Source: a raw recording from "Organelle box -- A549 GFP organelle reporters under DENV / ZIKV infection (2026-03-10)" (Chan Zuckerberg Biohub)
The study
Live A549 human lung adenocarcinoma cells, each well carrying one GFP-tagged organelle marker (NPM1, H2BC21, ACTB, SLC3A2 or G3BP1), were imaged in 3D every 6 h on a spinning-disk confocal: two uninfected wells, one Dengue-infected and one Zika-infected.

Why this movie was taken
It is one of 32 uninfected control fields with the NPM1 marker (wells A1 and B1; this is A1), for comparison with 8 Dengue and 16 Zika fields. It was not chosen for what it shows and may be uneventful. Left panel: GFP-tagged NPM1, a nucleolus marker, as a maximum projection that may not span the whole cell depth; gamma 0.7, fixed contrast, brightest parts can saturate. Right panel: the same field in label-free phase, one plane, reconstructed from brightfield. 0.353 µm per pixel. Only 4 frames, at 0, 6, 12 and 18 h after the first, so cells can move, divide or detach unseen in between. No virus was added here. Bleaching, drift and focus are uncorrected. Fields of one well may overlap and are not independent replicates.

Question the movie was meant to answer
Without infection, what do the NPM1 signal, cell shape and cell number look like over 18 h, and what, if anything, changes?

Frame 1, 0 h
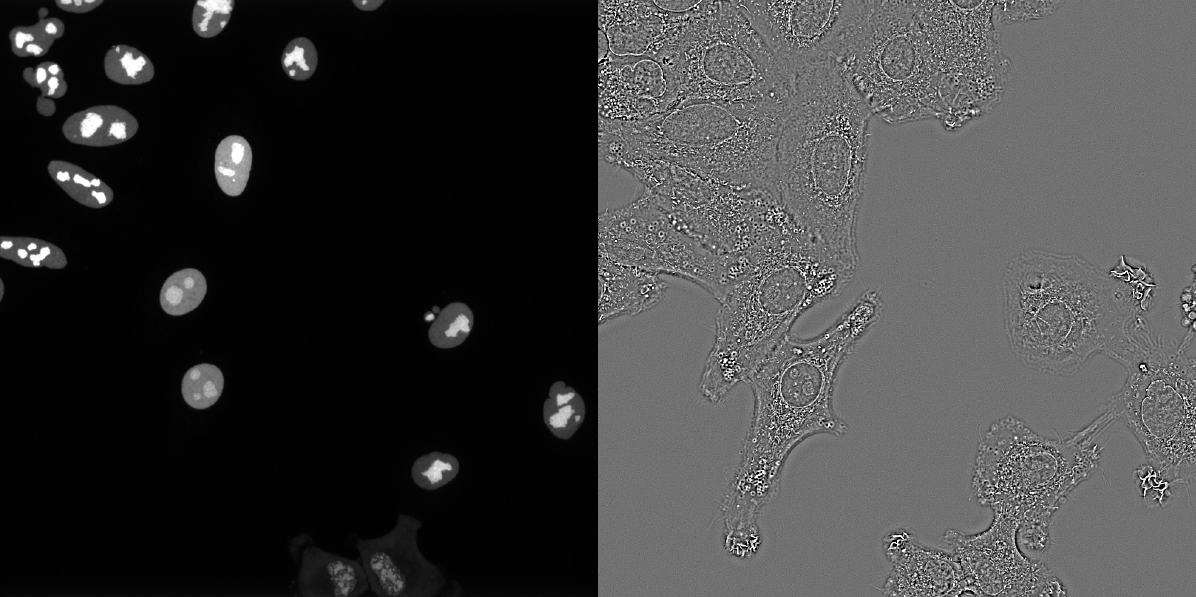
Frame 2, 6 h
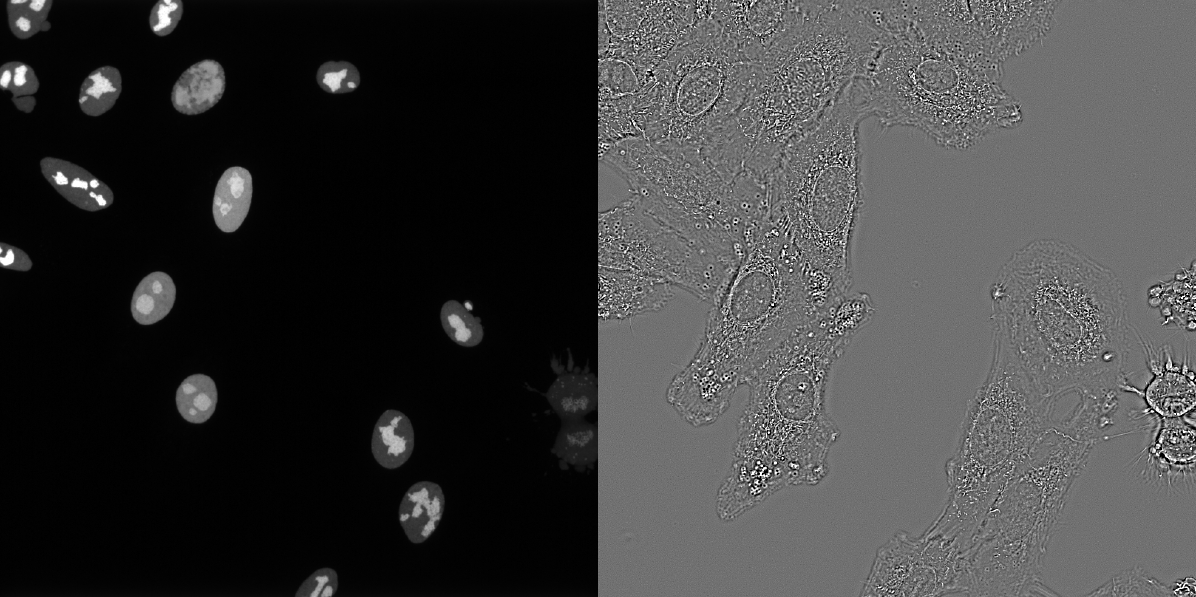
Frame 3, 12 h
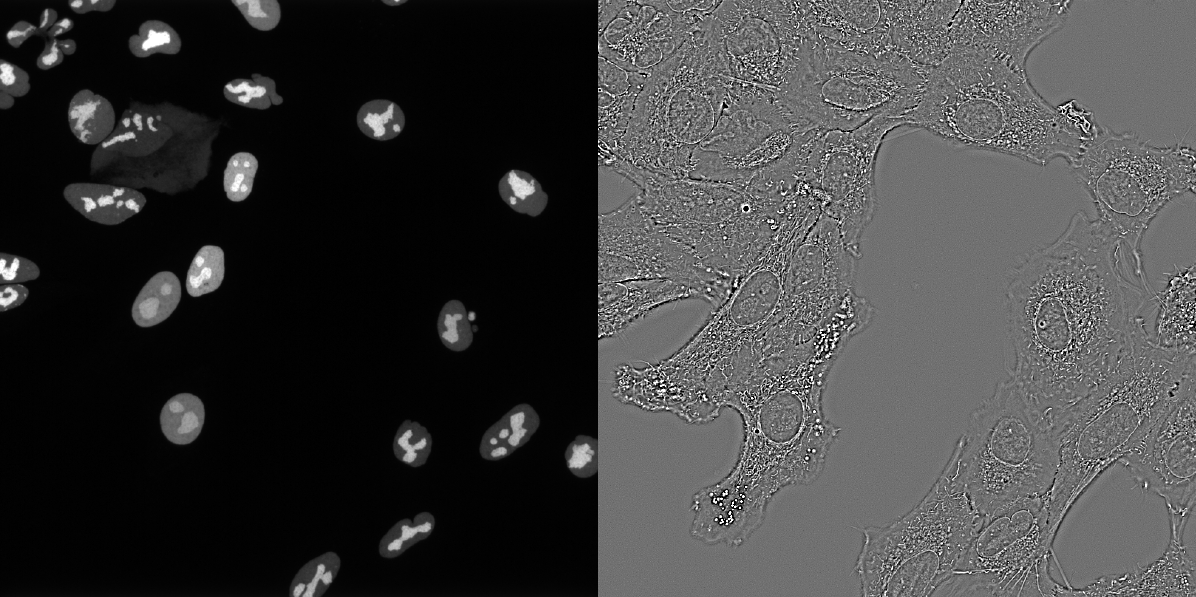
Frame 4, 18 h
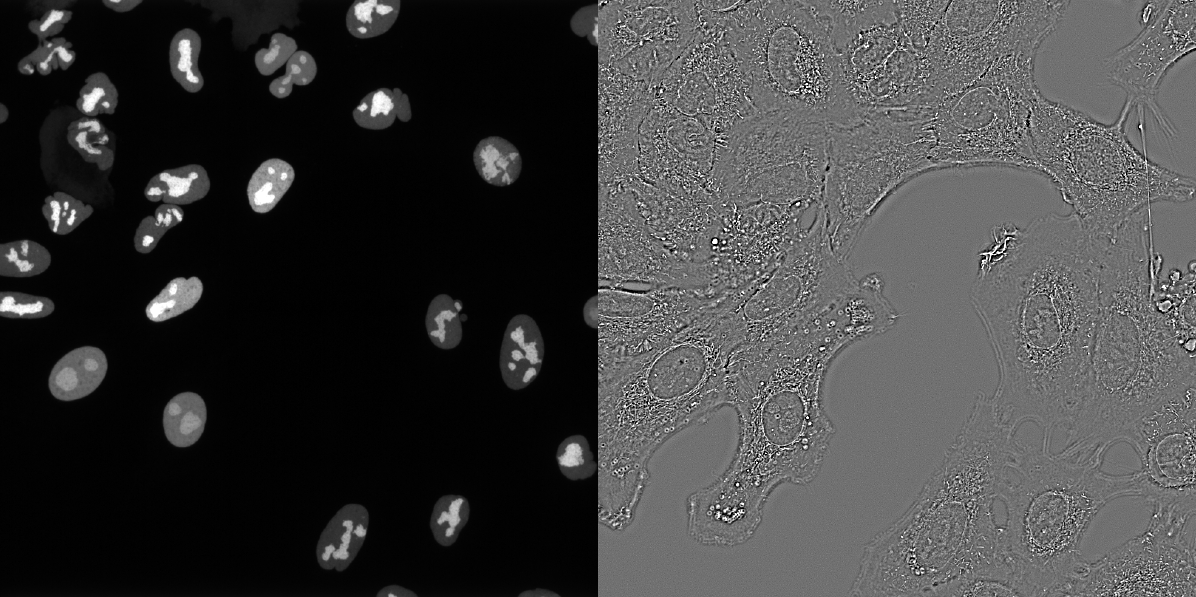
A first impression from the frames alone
Two adjacent cells keep rounded, weakly NPM1-enriched nucleoli for 18 h while staying spread and undivided. In all four frames both nuclei hold two or three smooth, rounded, faint nucleoli in a bright nucleoplasm (about 1.6-1.8 times contrast in the notes), while most neighbours have irregular, near-saturated nucleoli. The arrangement hardly changes: one larger and one smaller nucleolus in the upper nucleus is recognisable throughout. The nuclei enlarge. The lower cell goes from long and bipolar to broadly spread, so neither looks like a dying cell. Rounded nucleoli with NPM1 in the nucleoplasm are known from reduced rRNA synthesis, so a long-lived low-ribosome or arrested state is possible. A difference in the tagged NPM1 (expression, allele or clone) would explain it equally well. Persistence is seen; the cause is inferred.

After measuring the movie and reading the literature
Pale-nucleolus cells recur and can divide
The two cells with pale, round nucleoli are real, but about a quarter of the nuclei measured in six fields look pale in the same way, and three such cells each seem to have given two pale daughters, so a difference in the fluorescent tag is a likelier but untested cause than arrest.

NPM1 normally concentrates in nucleoli, and its release into the nucleoplasm is a known stress sign. The first reader noticed two neighbouring cells with faint, round nucleoli. The pixels agree in 2 of 2 cells and 4 of 4 frames: nucleoli are 1.6-1.8 times the nucleoplasm, unclipped, while most nuclei in the field are at 4-6. Edges stay sharp and both nuclei grow, by 37% and 24%. In the lower cell, three nucleoli become two by 12 h.

What cannot be tested comes first. There is no genotype, no stain for endogenous NPM1 or rRNA, and no 3D stack, so the cause stays open. A maximum projection could lower contrast or smooth outlines, and a strong artificial blur does pull high nuclei to about 2, although the pair's sharp edges speak against blur.

The rest of the dataset shows that the pair is not unusual. At 0 h, 12 of 50 uninfected and 5 of 21 infected nuclei have low ratios. Two groups, near 1.9 and 4.9, fit better than one over 240 uninfected nucleus-frames, at each time point, and among unclipped nuclei alone. Mean GFP per nuclear pixel is similar in both, so mainly its placement differs. Sixty of 64 automatic links keep their class.

The separation is not perfect. One nucleus drifts from 3.1 to 2.24, 12 of 240 nucleus-frames are intermediate, and one high nucleus looks low while apparently entering mitosis before two high daughters appear. A low snapshot alone does not establish class.

Three low mothers, one in each of three uninfected fields, appear to give six daughters, all low. They were chosen by eye and parentage spans 6 h gaps. This shows that some low-ratio cells can divide; it does not show that this pair can, and its 18 h without division is ordinary.

I favour a difference in the tagged NPM1 at about 0.62. GFP fusions of shorter NPM1 splice forms show more nucleoplasm than the full-length form in HeLa cells (PMC3902904). Left as new is the mixture inside one A549 reporter culture with three low-to-low divisions. A real difference in nucleolar composition (0.15) or an arrested state of the pair (0.10) is not excluded. Nucleoli in low cells are slightly rounder, which a label difference does not predict, but the effect is weak without the pair in two A1 fields, and phase could not settle it.

The practical point, for the six fields opened, is that low NPM1 enrichment occurs without virus and should be separated before it is read as an infection effect. My searches found no report of it.

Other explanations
1) Lasting endogenous low-NPM1-partition or low-ribosome state that still divides (about 0.15). For: solidity higher in low nuclei (0.895 vs 0.84) and nucleolar area fraction smaller (0.23 vs 0.27). Against: no direct evidence; many low nuclei have bar-shaped or irregular nucleoli. Not separable from the tag explanation with these data.
2) Stress, senescence or arrest of this pair (about 0.10). For: NPM1 release is a recognised stress sign; neither cell divides. Against: nuclei grow, cells spread, no caps; three other low cells apparently divided. 18 h without division is ordinary (established knowledge), and since the pair was not seen to divide this is not excluded for them.
3) Cell-cycle redistribution (about 0.03 for the pair). Shown to cause some other low values, but the pair keeps intact nucleoli for 18 h.
4) Projection, focus or clipping (about 0.05). See observation checks. A 3-px blur leaves high-class medians at 2.9-3.2 but its minimum falls to 1.79 at 12 h, and a 5-px blur gives medians 2.0-2.4, so strong blur could imitate the low ratio; the sharp edges argue against blur. A maximum projection could lower contrast by adding bright nucleoplasm from other planes, or smooth outlines; this cannot be tested without stacks.
5) Overexpression (about 0.05). Against: similar mean GFP. For: the third bright nucleus in main has clearly more GFP than its neighbours (sum 928-1016), so expression may matter for that lineage.

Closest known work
Nearest: PMC3902904 (passages opened). EGFP-B23.1 is mainly nucleolar in HeLa cells; EGFP-B23.2 is in nucleoplasm and nucleolus; B23.3 is mainly nucleolar but clear in nucleoplasm. Same: changing the tagged NPM1 gives a nucleoplasm-rich pattern. Differs: transient expression of separate constructs. Left as new: two groups within one A549 reporter culture, with three low-to-low apparent divisions.
PMC5133708 (passages opened): stress moves NPM1 to the nucleoplasm, within about 20-30 min for peroxide. Differs: acute and induced.
PMC6551681 (passages opened): review; translocation, segregation and caps as stress signs. Differs: no stressor, no caps.
PMC10956046 (abstract only): ZNF692 knockdown puts NPM1 in rings. Differs: knockdown.
PMC5707013 (abstract only): NPM1 variant R2 lacks the nucleolar localisation domain. Differs: expression in leukaemia.

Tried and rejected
The four apparent class switches were checked: one linking error; one most likely a link from a high cell to another cell's daughter; one high nucleus passing through a mottled, prophase-like stage; one real drift across the threshold. 'Class never changes' is therefore rejected as too strong.
Phase as an independent view of nucleoli: uninformative, since texture did not separate nucleolus from nucleoplasm in either class.
Roundness as the defining trait: rejected. Solidity at least 0.92 in 24/64 low and 25/176 high nucleus-frames, 8 of the 24 being this pair; without the pair the main-movie medians are 0.85 and 0.82, and in uninfected1_6 0.85 and 0.84.
Origin of the low pair at 18 h at the top of main, and of the just-divided low pair at 18 h in uninfected2_3: not resolved, so not counted.
No systematic comparison of division rates was made. Border nuclei are excluded and lobed nuclei may be split.

